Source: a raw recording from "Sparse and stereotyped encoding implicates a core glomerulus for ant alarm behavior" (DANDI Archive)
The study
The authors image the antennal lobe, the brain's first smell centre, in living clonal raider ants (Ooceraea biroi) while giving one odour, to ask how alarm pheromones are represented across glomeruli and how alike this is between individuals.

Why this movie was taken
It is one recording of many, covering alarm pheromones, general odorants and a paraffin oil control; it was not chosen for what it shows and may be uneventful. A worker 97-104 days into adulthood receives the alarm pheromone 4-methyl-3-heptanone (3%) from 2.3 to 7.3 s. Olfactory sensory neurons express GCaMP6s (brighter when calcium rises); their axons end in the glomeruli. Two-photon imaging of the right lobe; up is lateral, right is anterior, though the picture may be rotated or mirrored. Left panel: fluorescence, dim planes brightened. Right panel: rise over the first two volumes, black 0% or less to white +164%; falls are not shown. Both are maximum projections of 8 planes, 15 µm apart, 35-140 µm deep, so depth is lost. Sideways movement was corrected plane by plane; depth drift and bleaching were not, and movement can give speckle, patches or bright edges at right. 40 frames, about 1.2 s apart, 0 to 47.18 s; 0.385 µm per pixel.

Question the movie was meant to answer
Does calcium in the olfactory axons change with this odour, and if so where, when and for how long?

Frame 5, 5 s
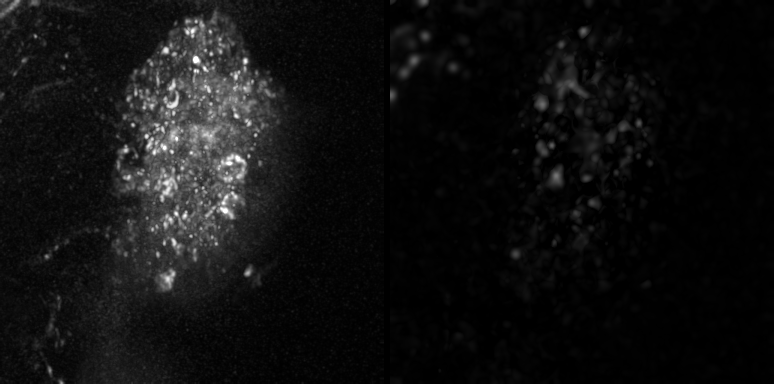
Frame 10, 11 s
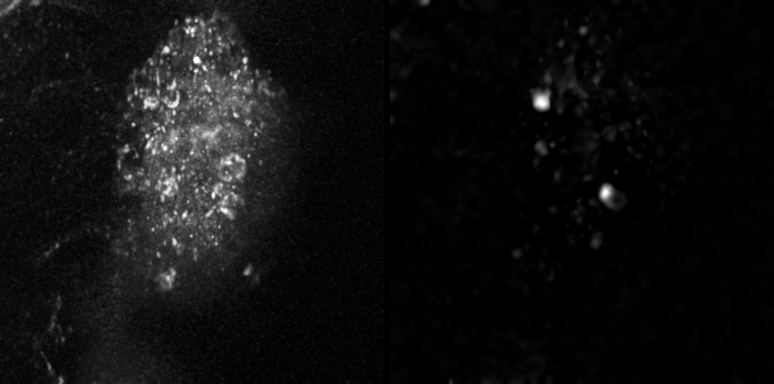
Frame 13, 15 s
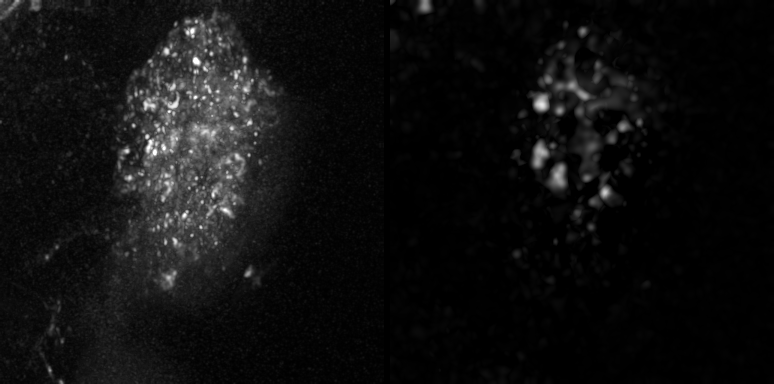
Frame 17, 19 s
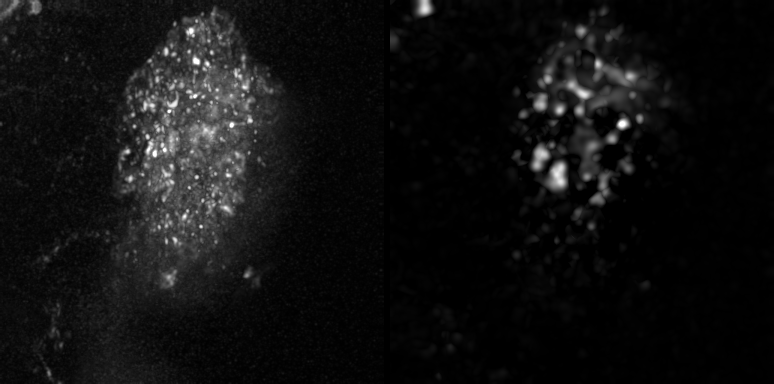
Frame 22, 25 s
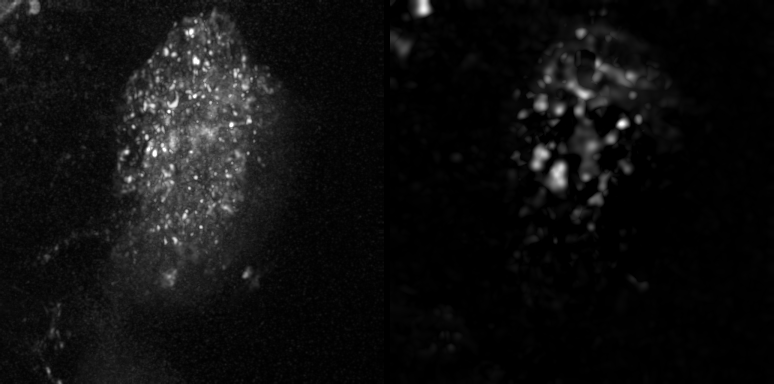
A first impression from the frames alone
Sensory axons keep raised calcium about 40 s after a 5 s alarm pheromone pulse, through two depth jumps. The site rises at 4.8 s, peaks near 10 s at about 150% above baseline, then levels near 60%. At 45 s the forked rise, anterior spot and posterior patches collapse together, yet this site remains and looks at least as compact as just before. That is hard to explain by displacement. GCaMP6s decay in other preparations takes seconds, so continued firing, trapped odour or slow calcium clearance in these axons is inferred. A lasting input trace of an alarm signal could keep the ant alert, which is a guess. The notes report a similar lasting rise at 48%.

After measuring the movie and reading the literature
One ant smell-centre spot stays active after pheromone
In one ant given the alarm scent for five seconds, in both recordings made from it, one small spot in the brain's smell centre still showed raised calcium 40 seconds later, while other spots driven by the stronger puff had mostly faded; the cause is unknown, and similar lingering responses are known in fly smell neurons.

A clonal raider ant received 4-methyl-3-heptanone for 5 s. One small posterolateral spot of receptor axons brightened by 4.8 s and was still about 40% above baseline at 47 s. Is this lasting calcium, or moving tissue? The claim rests on 2 of 2 movies of one ant. A second ant, a reference channel and an odour measurement are missing.

Movement is severe. The tissue drifts in depth between about 12 and 19 s, snaps partly back at 45 s and drifts again. In the drifted interval, parts of the lobe that never responded look as bright as the spot: null disks reach 134%, and the spot ranks only at the 75th percentile. That plateau proves nothing on its own, and maximum projection of planes 15 um apart could make one. The return at frames 38-39 is a natural test. Texture around the spot regains 0.93 correlation with the early frames. Fork, posterior patches and anterior spot fall about four-fold while the site does not change. Its brightness relative to surround, +42%, exceeds all 399 null disks, and its dF/F exceeds 99.7%. The reader's central point holds for those two frames. The 60% level does not: the signal falls with a time constant near 13 s to an offset near 34%.

The stronger evidence is the same ant at 48%, where the picture is steadier. The matching site, about 1.6 um off after local registration, holds 72% of dF/F late from a peak of 109%, and 79% of its peak when measured against its surround. Of six responding peaks, it alone keeps more than half its rise. A neighbour 8.7 um away falls from 73 to 11%. The strong anterior site falls from 134% to about zero, but its surround also darkens by 30%; relative to that surround it keeps a quarter of its peak, so full recovery there is unproven. In another ant, two of three hexanol sites fall to 11-12% and one keeps 39%. Some persistence is therefore not unique, and fast decay is possible with this indicator and rig.

The mechanism is untested. Receptor-specific slow termination is documented in fly Or42b neurons, which fire for minutes after brief pulses of some odorants. Slow clearance in these axons is possible. So is residual odour seen by a more sensitive receptor: the site leads the anterior one by a frame at both doses and lasts more at the higher dose. No behaviour was recorded.

The source paper could not be opened. The group's later paper plots 48% time series that include earlier 90-day data and reports slower decline of the PGb response to 3-hexanone with age. Persistence is probably visible in their averages. I rate it a real but modest new case of a known kind.

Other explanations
1. Depth drift or projection alone. Both panels are maximum projections of planes 15 um apart, and the dF/F panel takes the largest value among planes, so the late value could come from another plane than the peak; this can and does create false patches (null disks up to 134% in frames 29-36). AGAINST as sole cause: site unchanged at the frame-38 return, contrast above all null disks, and the repeat at 48% in steadier tissue. About 15%.
2. Lingering odour in tubing, chamber or antenna. FOR: no odour measurement; persistence is larger at 48% than 3%; the site leads the anterior site by one frame at both doses (20% crossed at frame 5 against 6; half-peak at 6 against 7), as a more sensitive receptor would. AGAINST: other glomeruli decline in the same trial, which does not exclude it. About 30%.
3. Slow indicator kinetics as a general property. AGAINST: a neighbour in the same trial, and two hexanol glomeruli in another ant, fall with tau 12-20 s. Slow clearance specific to these axons remains possible, about 25%.
4. Bleaching: would lower, not raise, late values; surrounds fall 5-10% near the site. It or drift may exaggerate the anterior site's decay.
5. Display clipping: hides the 3% and part of the anterior peak, not late values; no clipping at the 48% site in frame 9.
6. Local presynaptic modulation: untested.

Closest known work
Nearest in organism, PMC11265976 (opened): same ant, line, indicator and odour; glomerular time series plotted. Text says the PGb response to 3-hexanone 'declined more slowly in old versus young ants'. Differs: different odorant, age contrast, no statement in the passages read about heptanone persisting 40 s.
Nearest in phenomenon, PMC4735300 (opened): fly ab1A/Or42b neurons fire for minutes after a 0.5 s pulse of methyl 2-propenoate; for methyl propionate, two other receptors do not stay on, which argues against lingering odour there. Differs: fly, spikes, not a pheromone.
PMC5960692 (opened): 'prolonged' calcium responses outlasting a 10 s odour in fly receptor axons. Differs: fly, general odours.
PMC6581506 (opened): axon calcium sustained on long timescales in flies; mainly adaptation during odour.
PMC3226658 (abstract opening only): calcium stores in fly receptor axon terminals; a mechanism lead.
LEFT AS NEW: at most one more glomerulus, species and pheromone for a known kind of response, in one ant.

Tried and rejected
Flat 60% plateau: rejected. The site standing out through the whole drifted interval: rejected, artefact disks are as bright. Anterior glomerulus of the 3% movie as a decay control: rejected, its texture is not restored (0.73 at frame 38). Anterior glomerulus of the 48% movie as proof of full return to baseline: withdrawn, it keeps +43% relative to its darkening surround. The neighbour at 3%: not usable, it barely responds (14% early). General slow GCaMP6s decay: rejected. Hexanol, ethanol and paraffin movies as direct controls for this glomerulus: other ants, glomerulus not registered. Behavioural alertness: no data.

